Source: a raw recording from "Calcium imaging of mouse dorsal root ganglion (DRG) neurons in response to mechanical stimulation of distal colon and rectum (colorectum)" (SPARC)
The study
The authors image mouse dorsal root ganglia (DRG, T12 to S1) kept attached to the colorectum ex vivo in warm Krebs solution, and map sensory neurons tested with mechanical stimuli (distension, mucosal shear) and chemical stimuli.

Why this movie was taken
It is one of many recordings made ganglion by ganglion, not chosen for what it shows. It films the T13 DRG of mouse 20200206 (female, 16.7 weeks, saline group). The stimulus, read from the file name, is probably graded colorectal distension (steps from 15 to 60 mmHg); onset times are not recorded. 'lyr2' may mean a second focal layer (unsure). VGLUT2 sensory neurons express GCaMP6f, brighter when calcium rises. Only a small share of a ganglion's neurons serve the colon. Top: widefield fluorescence, reduced in size. Bottom: the same field aligned, showing each spot's rise over its baseline relative to its surroundings (black none, white 4%), lightly smoothed in space and time; it hides field-wide changes, and movement, focus shifts or debris can light it up. Rings or crescents there are probably dust. 175 frames, one in 12 of 2100, over about 35 s (timed from this mouse's other recordings), so brief events may be missed. Scale not recorded.

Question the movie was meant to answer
Do any neurons in this ganglion change calcium during the recording, and if so which, when and for how long?

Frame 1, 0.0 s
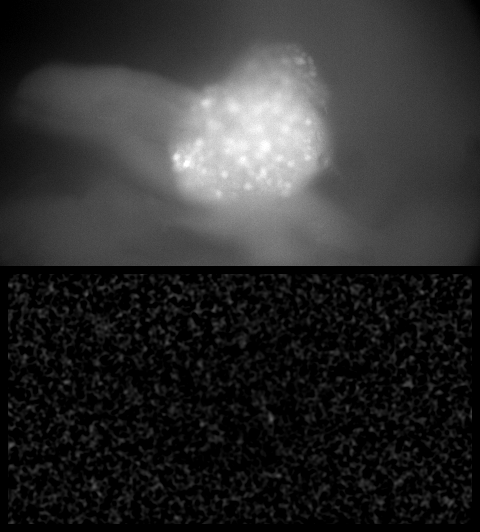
The T13 dorsal root ganglion holds the cell bodies of sensory neurons, each with a single axon that splits, one branch running to the periphery and the other to the spinal cord. When colorectal stretch opens mechanically gated channels in a colonic ending, spikes travel up the axon. Those that invade the soma open voltage-gated calcium channels, and GCaMP6f brightens, typically within a fraction of a second, then fades as calcium is pumped out. The soma thus reports activity arising far away in the gut wall. Graded distension, if that is the stimulus, would separate low-threshold from high-threshold afferents, and few of these cells should respond.

The ganglion now appears to be at rest. Dozens of VGLUT2 neurons stand out as round bright somata, crowded along the lower part and edges, over a haze from cells out of focus; a paler trunk, probably root or nerve, leaves to one side. Steady brightness reflects indicator amount, resting calcium and depth, so bright cells are not necessarily firing. The map of change shows only fine speckle, inside and outside the ganglion alike. One slightly stronger fleck lies near a bright central soma, too faint to call a calcium rise from a single frame.

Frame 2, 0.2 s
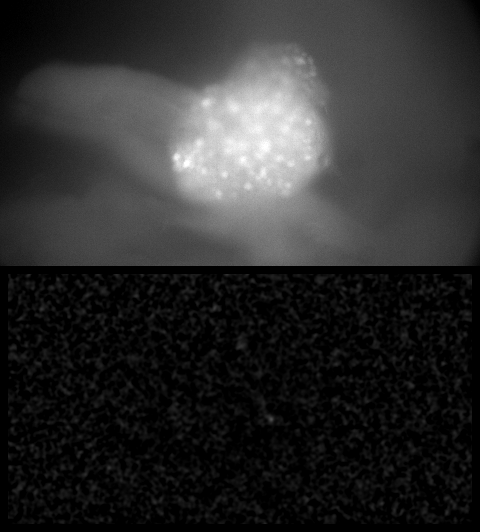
One neuron beside the bright central soma is probably already clearing calcium, while the rest of the ganglion stays quiet. The weak fleck is still in the same place but slightly dimmer, from roughly 1% to 0.8%, while the speckle around it has rearranged. Random noise should have reshuffled too, so this spot probably reflects a real, small excess of light over baseline, which makes it a better candidate than it seemed at the start.

Because it is dimming, this is not the rising phase of a calcium transient. The likeliest reading is the tail of a transient whose spikes fell before filming began. A tiny shift of so bright a cell against its darker surroundings could look similar, but the ganglion has moved by much less than a tenth of a soma's width.

A fainter patch near the ganglion's upper margin stands out better now that the speckle is lower, and traces of it may have been there from the first frame. No other soma brightens, and nothing here suggests that a stimulus has begun recruiting afferents.

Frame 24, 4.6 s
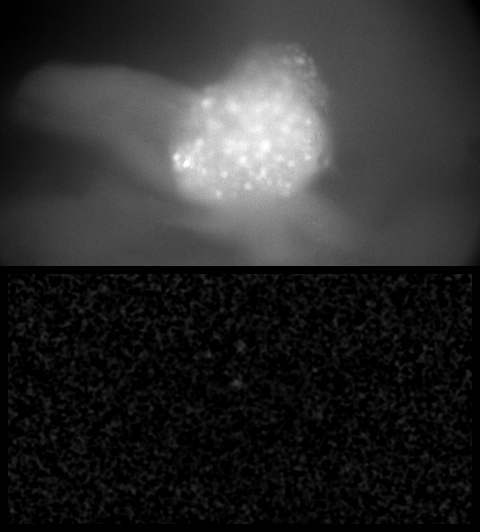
One neuron, blurred and perhaps deep in the upper central ganglion, raises its calcium and holds it, while another finishes clearing a load. The upper central spot is faint at 0.6 s, clear by 1 s and near 1% by 2 s, then waxes and wanes to 4.6 s. A neuron that starts to fire repeatedly could do this, with haze from other cells diluting its signal. The sharp somata keep their position and contrast meanwhile, so a general focus or tissue shift is unlikely, though this cell is too blurred to judge its own focus.

The fleck beside the bright central soma dies away with a time constant near 0.75 s. Such a smooth, single decay without tissue movement is what calcium clearance and indicator unbinding would give after spikes that ended before filming.

The patch near the upper margin stays in place at roughly 0.5 to 0.8%, so it is probably a third cell whose calcium was already raised at the start. These cells are not recruited together, so nothing marks a distension step.

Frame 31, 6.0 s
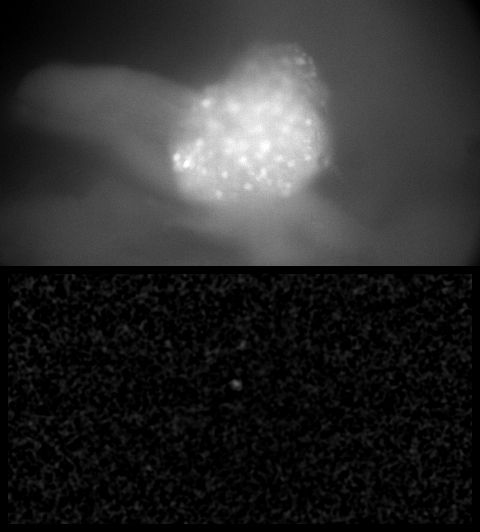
The neuron in the upper central ganglion is probably still accumulating calcium, and it is now the strongest candidate for real activity. Its signal climbs gradually from about 1% at 4.6 s to roughly 1.5% at 6.0 s and tightens into a compact patch about the size of a soma, without moving. A single spike or short burst would jump and then decay. A slow climb instead suggests repeated spikes, each adding calcium before the last load has been cleared, although light from overlying cells would make the true rise look smaller.

A shift of the ganglion should also light the edges of sharper, brighter somata, and none do, so movement is now less likely, though a local focus change is not excluded. The patch near the upper margin persists weakly without growing. With only one cell rising, this could be spontaneous firing or one sensitive afferent, and it does not by itself mark a distension step.

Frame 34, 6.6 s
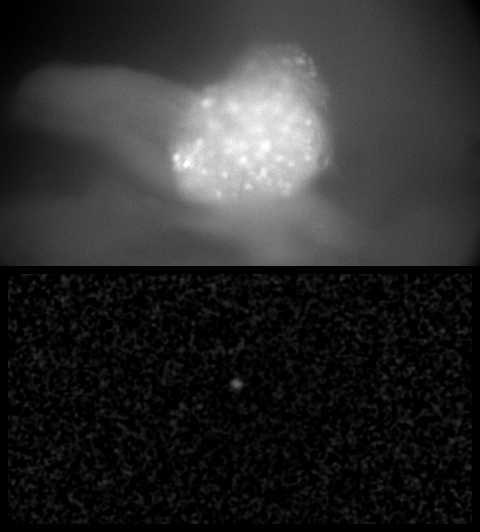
The neuron in the upper central ganglion is holding its raised calcium, with entry and removal now roughly in balance. Its signal stays near 1.5% above baseline from 6.0 to 6.6 s, with at most a slight further climb and no decay, and it becomes a rounder, more even patch without shifting. A soma filling evenly with calcium would look like this, whereas a lateral shift should leave a lopsided edge, so a cell is a better explanation than movement. A slow local focus change could still produce a round patch.

After a single brief burst, GCaMP6f would probably have begun to fade by now, so continued firing fits better, although 0.6 s is short and the smoothing in time hides individual spikes, and with them the firing rate.

The patch near the upper margin dips to about half a percent but stays in place, no more than its usual flicker, so it remains a weaker second candidate. No other neuron joins, so there is still no sign of a recruited group of colonic afferents.

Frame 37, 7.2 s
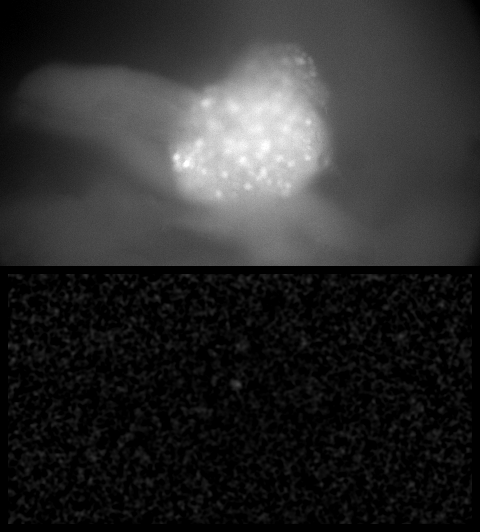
The neuron in the upper central ganglion is probably now clearing calcium faster than it enters, so the plateau I described at 6.6 s was brief. Its signal stays near 1.5% until about 6.8 s, then falls through 7.0 s to roughly 1% at 7.2 s, in the same place. If its firing has paused or slowed, pumps and exchangers would draw down the calcium, and GCaMP6f, which typically loses its signal over some hundreds of milliseconds, could follow a fall this fast. The signal has not reached baseline, so sparse spikes may continue, or clearance may be incomplete.

A local focus change that reverses could also rise and fall like this, and the fading patch is less even than before, which weakens my argument from its roundness. The patch near the upper margin returns faintly around 7.0 s but still does not grow. No other soma joins, so nothing yet points to a distension response.

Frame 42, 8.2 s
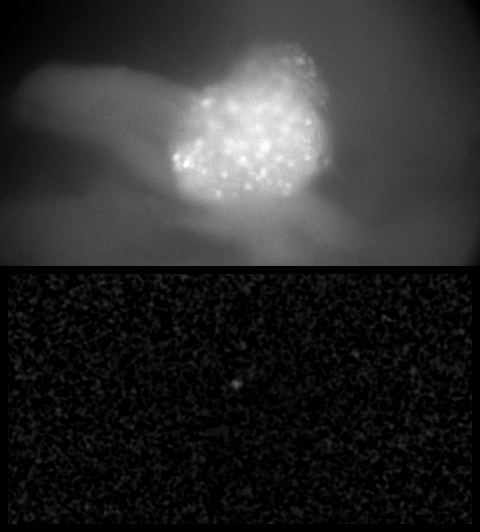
The neuron in the upper central ganglion is still holding raised calcium, so the clearance I inferred at 7.2 s did not continue. Its signal recovers from roughly 1% to about 1.5% by 7.6 to 7.8 s and stays near there to 8.2 s, in the same place and again as a compact, soma-sized patch. The dip could have been a short pause in firing followed by more spikes, but it is hardly larger than the flicker between frames, so I would not read separate bursts into it.

With its signal raised for several seconds, the cell outlasts what one brief burst would usually leave in GCaMP6f. Continued low-rate firing, or slow calcium handling in the soma, fits better. A steady local focus offset would also last this long, and the absence of a sharp onset keeps that open.

The patch near the upper margin lingers faintly without growing. No other neuron joins, so a distension response is still not evident.

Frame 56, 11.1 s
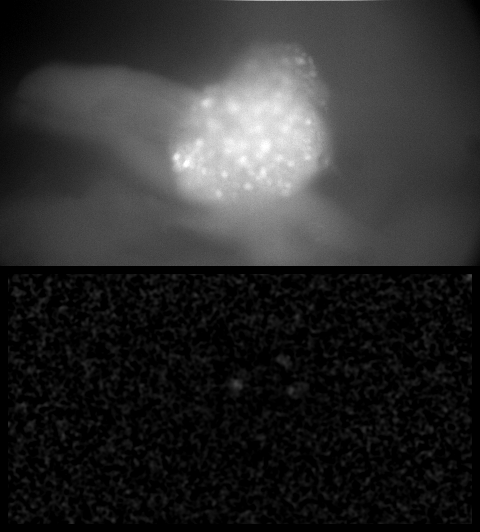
Two more neurons, both to one side of the upper central cell, probably fire briefly at about 11 s. The lower patch rises between 10.7 and 10.9 s and the upper one about 0.2 s later, peaking near 1% or less. A distension step could drive both, but other recordings of this ganglion, under distension and shear alike, show the same two spots flashing at separate times for under a second each. These are therefore probably real neurons that fire isolated spikes or short bursts whatever the stimulus, and the near coincidence here may be chance.

The upper central neuron holds about 1.5% until roughly 10.3 s, then falls to near 1% by 10.9 s, as slower firing would allow. A bright line creeps along the field's margin from about 10 s, but the somata keep their position and contrast, so it gives no reason to suspect a tilt or focus shift.

The patch near the upper margin begins to wane at about 10 s. A small soma at the ganglion's upper edge shows a first faint rise then, still uncertain.

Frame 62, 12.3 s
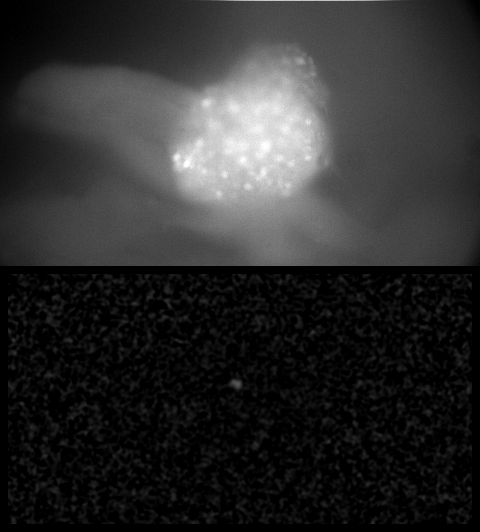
The two neurons beside the upper central cell clear their calcium within about half a second, so each probably fired a spike or short burst and stopped. The lower patch is almost gone by 11.3 s, and the upper one fades into the speckle by about 11.7 s. In intact DRG, GCaMP6f transients follow single action potentials this closely (PMC6513768). The bright line at the field's margin keeps strengthening while both patches vanish, and the somata do not move, so a tilt that reversed is a poor explanation. Such brief events do not resemble afferents held active by a sustained distension step.

The upper central neuron still holds raised calcium. Its signal recovers from near 1% towards 1.5%, compact though somewhat flattened, in the same place, as continued firing would maintain.

The small soma at the ganglion's upper edge is now rising slowly, to about half a percent. The patch near the upper margin continues to wane. These cells change in different directions at once, which argues against one shared movement or focus change.

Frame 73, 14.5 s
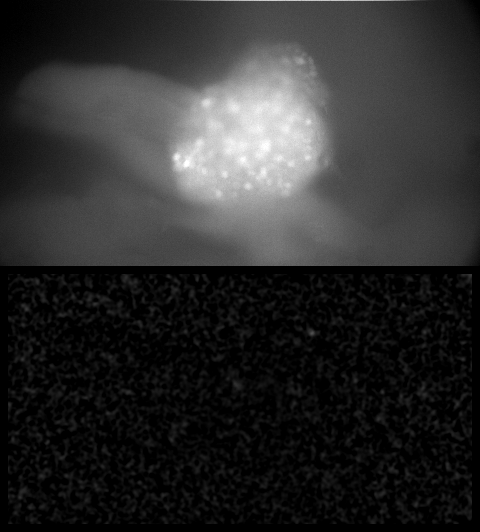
The neuron to one side of the upper central cell fires again, giving a second brief calcium transient at the spot that brightened at about 11 s. It rises at 13.9 s, peaks near 14.1 s and has largely faded by 14.5 s. A rise of similar size and duration in the same place makes an isolated spike or short burst a much better explanation than noise or focus.

The upper central neuron stays raised, at about 1 to 1.5%, until 13.9 s, then sinks to roughly half its signal by 14.5 s, in the same place. A pause or slowing in firing would do this as pumps clear the load. The sharp somata keep their contrast through the dip, so a focus change is less likely.

The small soma at the ganglion's upper edge continues its slow rise, from about half a percent to nearly 1%. The brightening is centred on the cell body rather than along one flank, as calcium filling a soma would give, and it continues while the central signal drops. Cells changing on such different schedules do not mark a distension step.

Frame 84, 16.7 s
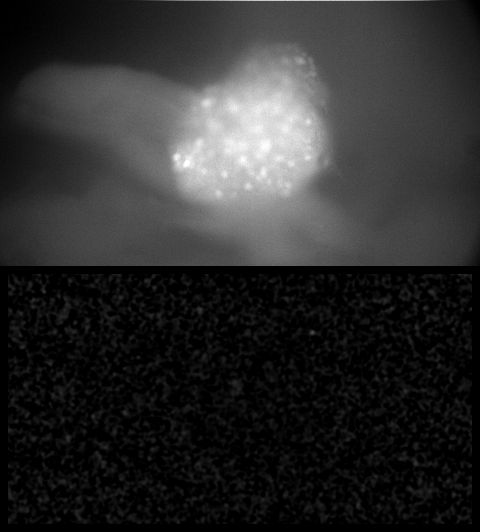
The upper central neuron resumes after its dip, then loses most of its calcium signal near 16.5 s. It is back by 14.9 s and stays near 1 to 1.5% until 16.3 s, in the same place, then sinks to a faint, diffuse patch at 16.7 s. A neuron firing irregularly could do this, with calcium drawn down in each pause and topped up by the next spikes.

The neuron at the ganglion's upper edge reaches its peak, near 1%, from about 15 to 15.7 s, then weakens to a smaller fleck by 16.7 s. Its rise took about five seconds, far slower than the transient of a single burst, so either its firing built up gradually or its calcium handling is slow. It peaked while the central signal was level and rose through the dip at 14.5 s, so a single shared movement does not explain both. The sharp somata elsewhere keep their contrast and place.

No other soma joins, so a distension response remains unsupported.

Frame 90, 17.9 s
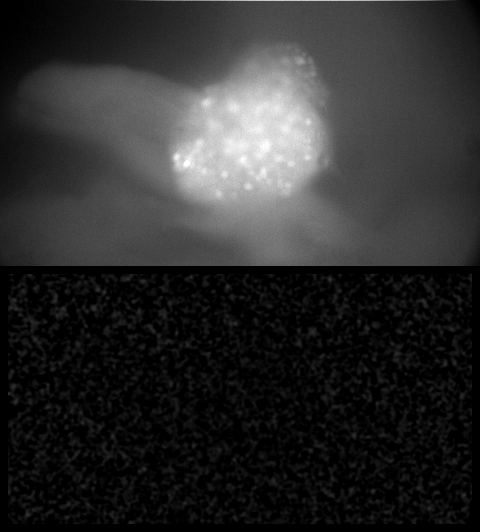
Both active neurons are running down towards rest, gradually rather than abruptly. The upper central neuron's patch is a faint trace at 16.7 s and sinks steadily into the speckle by about 17.9 s. The upper-edge neuron fades more slowly: its compact fleck is clear to about 17.1 s, and a broader remnant near half a percent is still there at 17.9 s.

For the central cell this decline is already longer than the dip at 14.5 s, which recovered within about 0.4 s. Firing that stops or thins out, with pumps and exchangers clearing what remains, fits well. The two fade at different rates and the ganglion does not move, so tissue settling back into its original focus is a weaker explanation. Low-rate firing too weak to rise above the noise would be invisible here.

The patch near the upper margin has also faded close to the speckle. No other soma brightens, so this interval gives no sign of a distension response.

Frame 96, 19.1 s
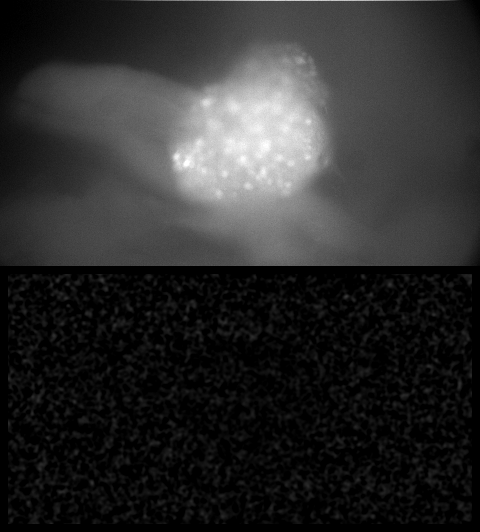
The ganglion becomes quiet, with no neuron starting a calcium rise between 17.9 and 19.1 s. The upper-edge neuron loses the last of its signal, from about half a percent to the speckle by 19.1 s. Its fall has taken about three seconds, roughly as slow as its rise, which suggests firing that tapered off or slow calcium handling in the soma. The upper central neuron has no patch that can be told from noise. Pumps and exchangers have had ample time to return its calcium near rest.

At about 18.9 s the ganglion jumps very slightly, by well under a tenth of a soma's width. Neither cell changes abruptly with it, so this displacement does not explain their fading.

If a distension step is being held now, none of the neurons visible at this depth is responding with sustained firing strong enough to detect. That could mean the pressure is below their threshold, that they serve other tissues, or that no stimulus is on. A few isolated spikes, or a rise shared by the whole field, would not show here.

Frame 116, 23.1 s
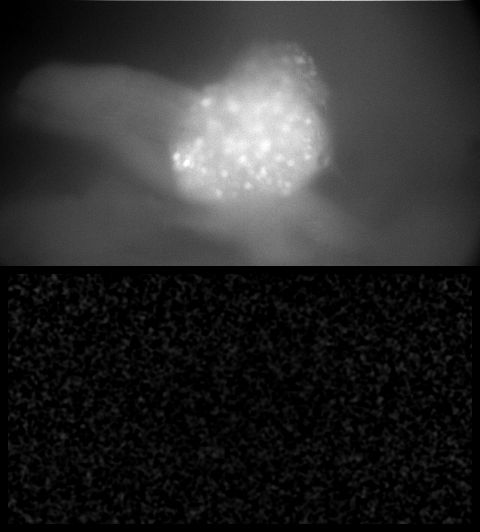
The upper central neuron probably fires once more, giving one brief calcium rise before falling quiet. A compact spot returns at exactly its place at about 19.3 s, peaks near 19.8 s at roughly 0.6 to 0.8% and decays to the speckle by about 20.9 s. No other spot in the ganglion brightens as much at that moment, so noise is unlikely. A spike or short burst followed by clearance would look like this, in contrast to its earlier long plateau. The ganglion has sat slightly displaced since 18.9 s, but it stays so to the end of this interval, long after the spot has gone, so movement is a poor explanation.

After 21 s no neuron shows a rise, and the upper-edge neuron stays silent. A held distension step strong enough to drive slowly adapting afferents at this depth should have kept some soma bright over these seconds, and none is. Either no effective stimulus is on, or these cells do not detect it.

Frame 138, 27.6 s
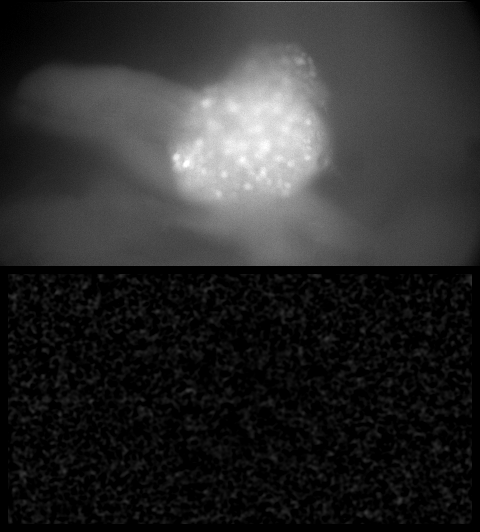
The ganglion stays at rest from 23.1 to 27.6 s, with no neuron showing a convincing calcium rise. The upper central neuron may add a very small one: a trace of about 0.3% at its place from 24.5 to 25.5 s, no larger than chance patches elsewhere in the ganglion. It also falls between two small jumps of the tissue, at about 23.7 and 25.2 s, so I would not count it as firing.

The upper central neuron has now lacked a clear signal since its last brief rise at about 20 s, and the upper-edge neuron has stayed silent. If the central cell's earlier signal was firing, it was one long episode of about 16 s followed by a short echo, not a rhythm that repeats every few seconds. Spontaneous activity that ran down, or an input that ended, would both fit.

The silence does not show that these neurons cannot sense colonic stretch. Without stimulus times, a gut at rest and a distension that recruits none of these cells look the same, and isolated spikes could be lost in the noise.

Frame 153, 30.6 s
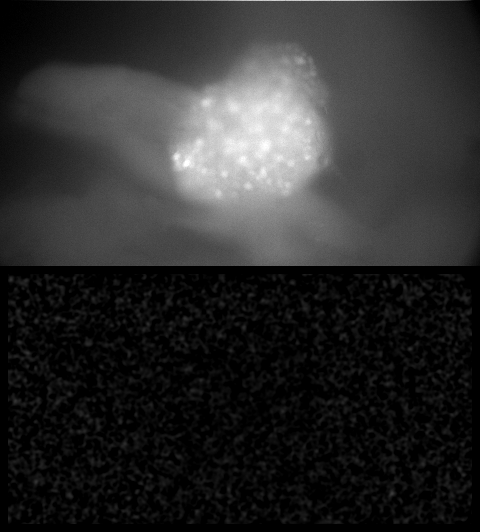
The ganglion stays at rest, with no neuron showing a convincing calcium rise between 27.6 and 30.6 s. A faint arc recurs from 27.6 to 29.6 s at the ganglion's margin near the nerve trunk. It never fills into a soma-sized patch or grows, and at 29.6 s a similar arc appears farther into the ganglion along with a straight line across the field. Calcium entering a soma should brighten the whole cell body. The ganglion sits slightly sideways throughout this stretch and returns at about 30.1 s, just as the arcs disappear, so a shift against dust or the camera's fixed pattern explains them.

The upper central neuron has been without a clear signal for about 10 s, since its brief rise near 20 s, and the upper-edge neuron has not resumed either. Their calcium has probably long since returned to rest, though this cannot separate a stimulus that ended from spontaneous firing that stopped. No group of afferents is recruited.

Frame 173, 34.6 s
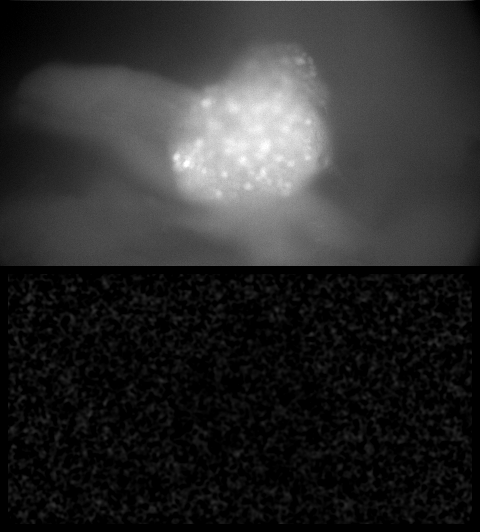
The neuron to one side of the upper central cell fires a third time, in an otherwise quiet ganglion. Its spot brightens at about 31.8 s, peaks near 32.2 s at roughly half a percent and fades by 33 s, in the same place as its transients at about 11 and 14 s. Three brief rises at one soma-sized spot, seconds apart, fit isolated spikes or short bursts with full clearance between them. Irregular spacing of this kind suggests spontaneous firing more than a held stimulus, though brief colonic inputs cannot be excluded.

A second fleck nearby, close to the bright central soma, waxes slightly at the same time on top of a slow drift, and another near the upper margin at 33.2 s barely exceeds the speckle, so I would not count either.

The upper central neuron stays silent, as it has since its brief rise near 20 s, and the upper-edge neuron has not resumed. No group of afferents is recruited, so nothing here shows a distension response at this depth, without showing that these neurons are insensitive to stretch.

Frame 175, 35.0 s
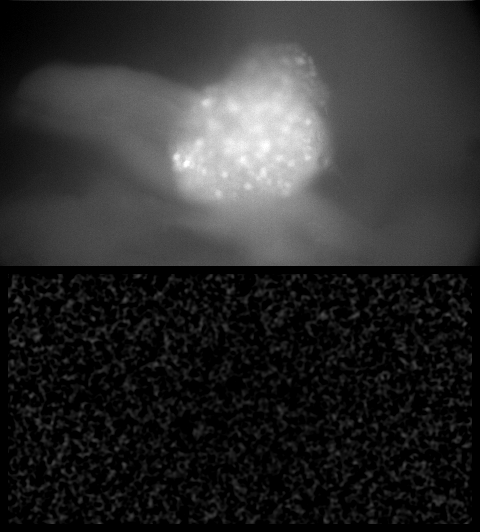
The ganglion is still at rest in the last 0.4 s, with no neuron raising its calcium. At 35.0 s the speckle becomes slightly stronger, but it does so across the whole field, including the background where there are no somata, and no flecks gather into a soma-sized patch. Neurons driven by a stimulus should brighten as separate cell bodies, so this is more likely noise, probably because smoothing in time has fewer frames to average at the end of the recording.

The upper central and upper-edge neurons both stay silent, and so does the cell that fired briefly near 32 s. The movie therefore ends with sparse, unsynchronised activity in a few cells behind it and no clear distension response at this depth.

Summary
The T13 ganglion holds sensory neuron somata whose axons reach the periphery and the spinal cord. Spikes that invade a soma open calcium channels, and GCaMP6f brightens until pumps clear the load. Most VGLUT2 neurons here kept steady fluorescence, but a few changed, each on its own schedule.

One neuron, blurred and therefore perhaps deep in the upper central ganglion, rose from about 0.8 s, held roughly 1 to 1.5% with dips, and faded between about 16.5 and 18 s. It rose once more, briefly, at about 20 s. A small soma at the upper edge rose slowly from about 10 to 11 s, peaked near 15 s and faded by about 19 s. A patch near the upper margin was raised from the start and waned between about 10 and 18 s. Two neurons beside the central cell gave brief transients, one at about 11, 14 and 32 s, the other at about 11 s. A cell by the bright central soma was clearing calcium as filming began. No group of afferents was recruited and held together.

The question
Yes, a few neurons probably change calcium. The upper central neuron is the clearest (absent at 0.0 s, compact at 6.6 s, reduced at 14.5 s, gone at 23.1 and 35.0 s). The upper-edge neuron (visible at 14.5 s) and, less surely, the upper-margin patch change slowly, and all three vary more than 570 comparison spots in the ganglion. The brief transients last under about a second. Tissue shifts were far smaller than a soma, and sharp somata kept their contrast within about 2%, so movement or general defocus is unlikely to explain these changes. Without onset times, none can be tied to distension. Isolated spikes, rises shared by the whole field, and cells at other depths could be missed.

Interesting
1. The central neuron's signal lasted about 16 s. A published protocol for this kind of preparation uses 5 s steps at four pressures (PMC6513768), so a response to distension would have about this length. Yet a cell at the same place was also active for over 20 s in one shear recording of this ganglion, and silent in another. It could answer both stimuli or fire spontaneously. Confidence is moderate that it is a firing neuron, low on the cause. Pressure-logged repeats with unstimulated controls would tell.

2. The two briefly active neurons flash repeatedly at the same places in the three other recordings of this ganglion examined, two with shear and one with distension. This suggests ongoing sparse firing unrelated to the stimulus. In DRG, GCaMP6f transients follow single spikes up to 4 Hz (PMC6513768), so each may be one or a few spikes. Confidence is moderate. Blocking conduction in the peripheral nerve would show whether the spikes arise in the periphery.

3. The upper-edge neuron took about five seconds to rise and several to fall, far slower than these transients. Gradually changing firing or slow calcium handling could do this. Confidence is low. Full-rate traces with simultaneous axon recording would separate them. The dark disc at the central cell's place at 35.0 s is better explained by a baseline raised by its long active period, plus slow drift, than by a calcium undershoot.

